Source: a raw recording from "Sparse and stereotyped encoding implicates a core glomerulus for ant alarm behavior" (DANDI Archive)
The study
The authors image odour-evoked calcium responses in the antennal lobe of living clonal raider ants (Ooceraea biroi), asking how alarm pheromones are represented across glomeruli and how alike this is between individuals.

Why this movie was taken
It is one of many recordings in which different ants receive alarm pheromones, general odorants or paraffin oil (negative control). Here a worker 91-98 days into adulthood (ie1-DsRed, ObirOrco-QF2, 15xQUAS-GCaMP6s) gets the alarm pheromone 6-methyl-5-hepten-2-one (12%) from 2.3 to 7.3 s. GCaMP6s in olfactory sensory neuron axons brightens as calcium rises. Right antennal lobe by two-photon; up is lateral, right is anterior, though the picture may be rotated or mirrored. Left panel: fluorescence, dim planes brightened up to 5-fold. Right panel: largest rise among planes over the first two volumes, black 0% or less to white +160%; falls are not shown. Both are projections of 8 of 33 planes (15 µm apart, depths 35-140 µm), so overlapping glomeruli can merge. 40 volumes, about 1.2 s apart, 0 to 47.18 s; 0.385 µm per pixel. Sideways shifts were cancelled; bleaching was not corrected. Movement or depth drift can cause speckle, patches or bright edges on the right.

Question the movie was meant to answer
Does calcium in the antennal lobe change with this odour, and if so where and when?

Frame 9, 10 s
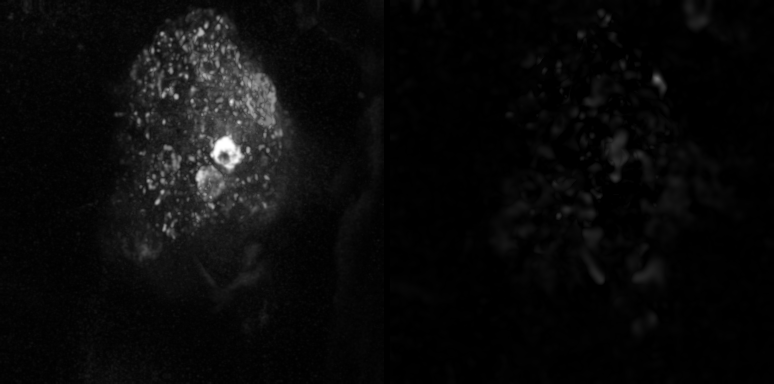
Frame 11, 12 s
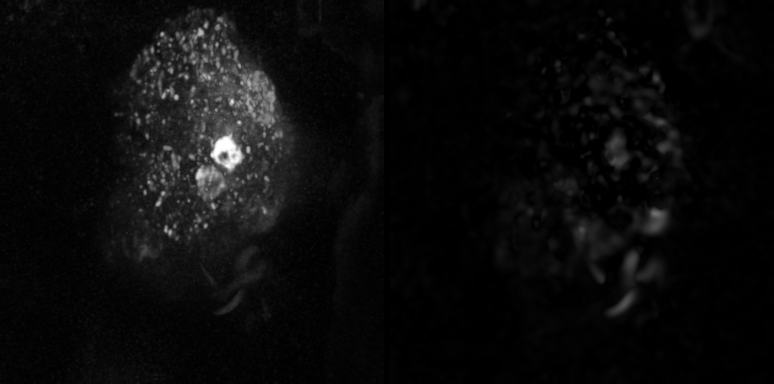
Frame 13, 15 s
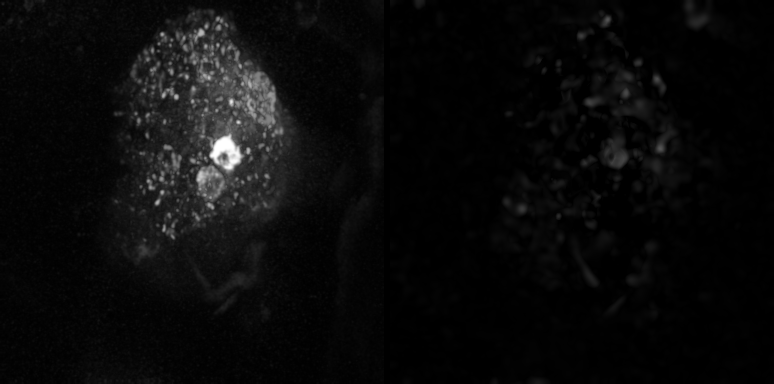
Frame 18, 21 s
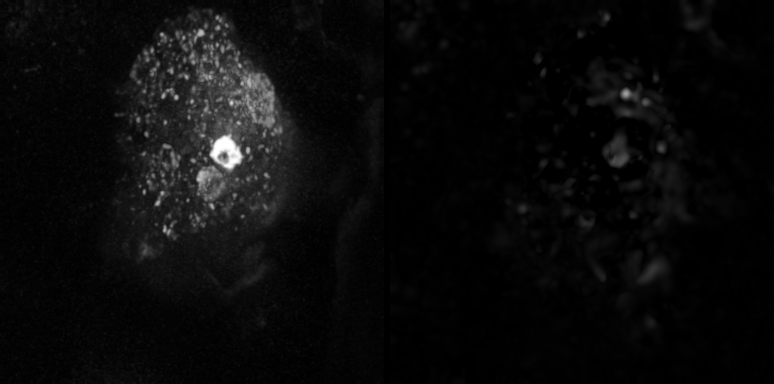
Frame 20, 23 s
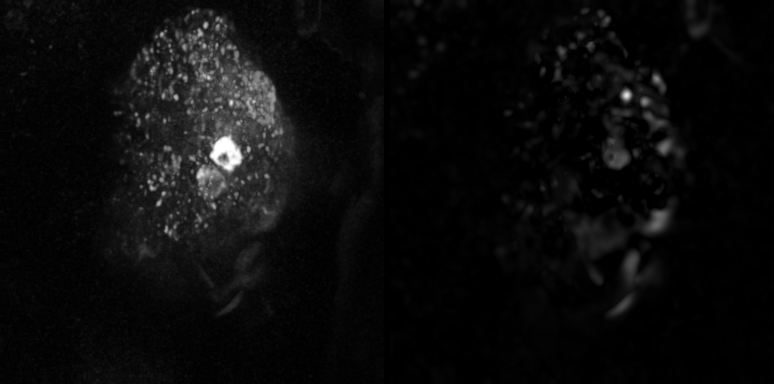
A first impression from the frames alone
One glomerulus holds a calcium rise for more than 30 s after a 5 s odour pulse. Frames: the ring brightens from about 10 s, plateaus at about 17-31 s, declines slowly and is still partly raised at 45-47 s, while its bright neighbour and the rest of the lobe dim. It keeps its rise across several tissue arrangements and regains it at 42 s after the large displacement. Known: GCaMP6s normally decays within a few seconds once calcium clears. Inference: the input outlasts the command, through lingering odorant at the antenna, slow receptor deactivation, sustained firing or slow terminal calcium clearance. A lasting alarm input would suit a state that outlives a brief puff, but local displacement could contribute.

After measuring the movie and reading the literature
Ant smell response far outlasts the odour puff
After a five-second puff of an alarm scent, one spot in the ant's smell centre brightened late and stayed bright for about half a minute, as it did in all three trials of this ant and, on less complete evidence in one case, in two other ants; whether the scent lingered or the nerve cells did is untested.

Two things this reading needs could not be tested: a paraffin-oil trial and a measurement of odour at the antenna. What follows is about the brightening; its cause is inferred.

When an alarm odour reaches a clonal raider ant's antenna, receptor axons in a few glomeruli should fill with calcium and empty when the odour goes. Here the central ring-shaped glomerulus fills late and stays full. It starts near 10 s, after the commanded pulse ended, and plateaus at 17-31 s while its neighbour and the rest of the lobe dim. Many of its pixels are clipped, so I used never-clipped ones and compared each late frame with the early frame whose surroundings matched best. The ring is 43-48% brighter at 17-31 s and 22% brighter at 37.5-47 s, beyond every control disk. The end of the trace is weak: the raw level is back to that of frame 1, a larger disk shows only +3%, and the right panel halves by 36 s.

It repeats with this odour. In 5 of 5 movies (three trials of this ant, one each of two others) a similarly placed glomerulus rises beyond all control disks. In 4 of 5 it is still raised on matched frames after 37 s; the fifth, rec_15994278, has no matched frame that late. Onset is not always late: there it begins at 3.6 s.

Could the projection have made it? Only 8 of 33 planes are projected, so a depth shift could brighten this resting-bright ring, and may contribute in the main movie. It is unlikely in rec_15999954, which hardly moves, where the glomerulus rises 81% in never-clipped pixels and the whole surrounding disk 39%.

Whether the slowness is special to alarm is open. One ethylpyrazine movie has a long right-panel trace, +174% and still above half at the end, but the left panel shows no rise. Within rec_15999954 a second spot decays faster. Lingering odour with receptors of different sensitivity, or receptors that switch off slowly, would both fit; that 3% lasts no less than 12% decides neither.

The source paper was not readable. The nearest paper opened, its follow-up, takes peaks from frames 9-14 and sums to frame 40, so its authors evidently expect late, long responses and probably plot them. Fly receptor neurons can respond for minutes after a half-second puff, and lingering odour is a recognised, unresolved alternative.

Verdict: a sound observation with an ordinary likely explanation. What may be new is only a stated duration for this pheromone.

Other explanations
1. Neuronal persistence (slow receptor termination, sustained firing, slow terminal calcium clearance), about 30% as main cause. For: unequal offsets of two spots in one movie; the 3% trial lasts no less than 12%. Against: nothing separates it from lingering odour. Untested.
2. Movement or depth drift, about 8% as main cause. The picture is a maximum projection of 8 of 33 planes 15 um apart, so a shift in depth could bring brighter tissue of this resting-bright glomerulus into a sampled plane; its dark centre changes place, and texture matching cannot exclude a local shift. Against: all three trials of this ant show it despite different movements; rec_15999954 is nearly still (structure correlation at least 0.95) and shows +81% unclipped in 12 of 12 matched frames (minimum +71%), and its whole 24 px disk rises 39%, so light was added, not just redistributed. Ring brightness against sharpness: r 0.30, -0.43, 0.16. In the main movie alone, drift could account for part of the size.
3. Air-switch, solvent or spontaneous rise, about 7%. Untested: no paraffin-oil file. The follow-up paper required a constant baseline to paraffin oil before proceeding.
4. Display scaling: excluded as the cause; fixed contrast, and clipping lessens the rise.

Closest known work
PMC11265976 (opened, nearest): same species, preparation and indicator, 5 s pulse, peak measured after the pulse, full-length traces; slower decline for 3-hexanone in PGb of old ants. Left as new: only a stated duration for 6-methyl-5-hepten-2-one, and even that may be plotted in the unread source paper. That our ring is PGb is an inference.
PMC4735300 (passages opened): fly Or42b neurons fire for minutes after a 0.5 s pulse of particular odorants. Same: response far outlasts the pulse. Differs: fly, electrophysiology, other ligands.
PMC4994068 (passages opened): strong odour gives sustained fly OSN activity; lingering odour against intracellular cascades left unresolved. Same ambiguity, shorter time.
PMC5960692 (passages opened): on, off and prolonged GCaMP responses in fly OSN axons, mostly back to baseline within a 20 s recording.
PMC11449909 and PMC9941220 (abstracts only): moth pulse-duration coding; clonal raider ant alarm pheromone.

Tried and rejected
Drift as the whole cause: texture-matched frames, control disks, larger disks and sharpness, not supported across movies, but not excluded locally. Saturation making the plateau: never-clipped pixels rise more. Right panel of the 12% repeat (rec_16003089): discarded, its first two volumes are displaced and the whole lobe lights up from frame 3. Right panel of the 3% trial: not used for duration; it mixes with movement patches. Ethylpyrazine left panel: negative, so my first draft's claim that the long response is general to odours was narrowed to one right-panel trace. rec_15994278: late matched frames absent. First onset scripts failed and were rerun. Spot at (235,93) rises at 20.6 s but is a few pixels wide and may be movement.

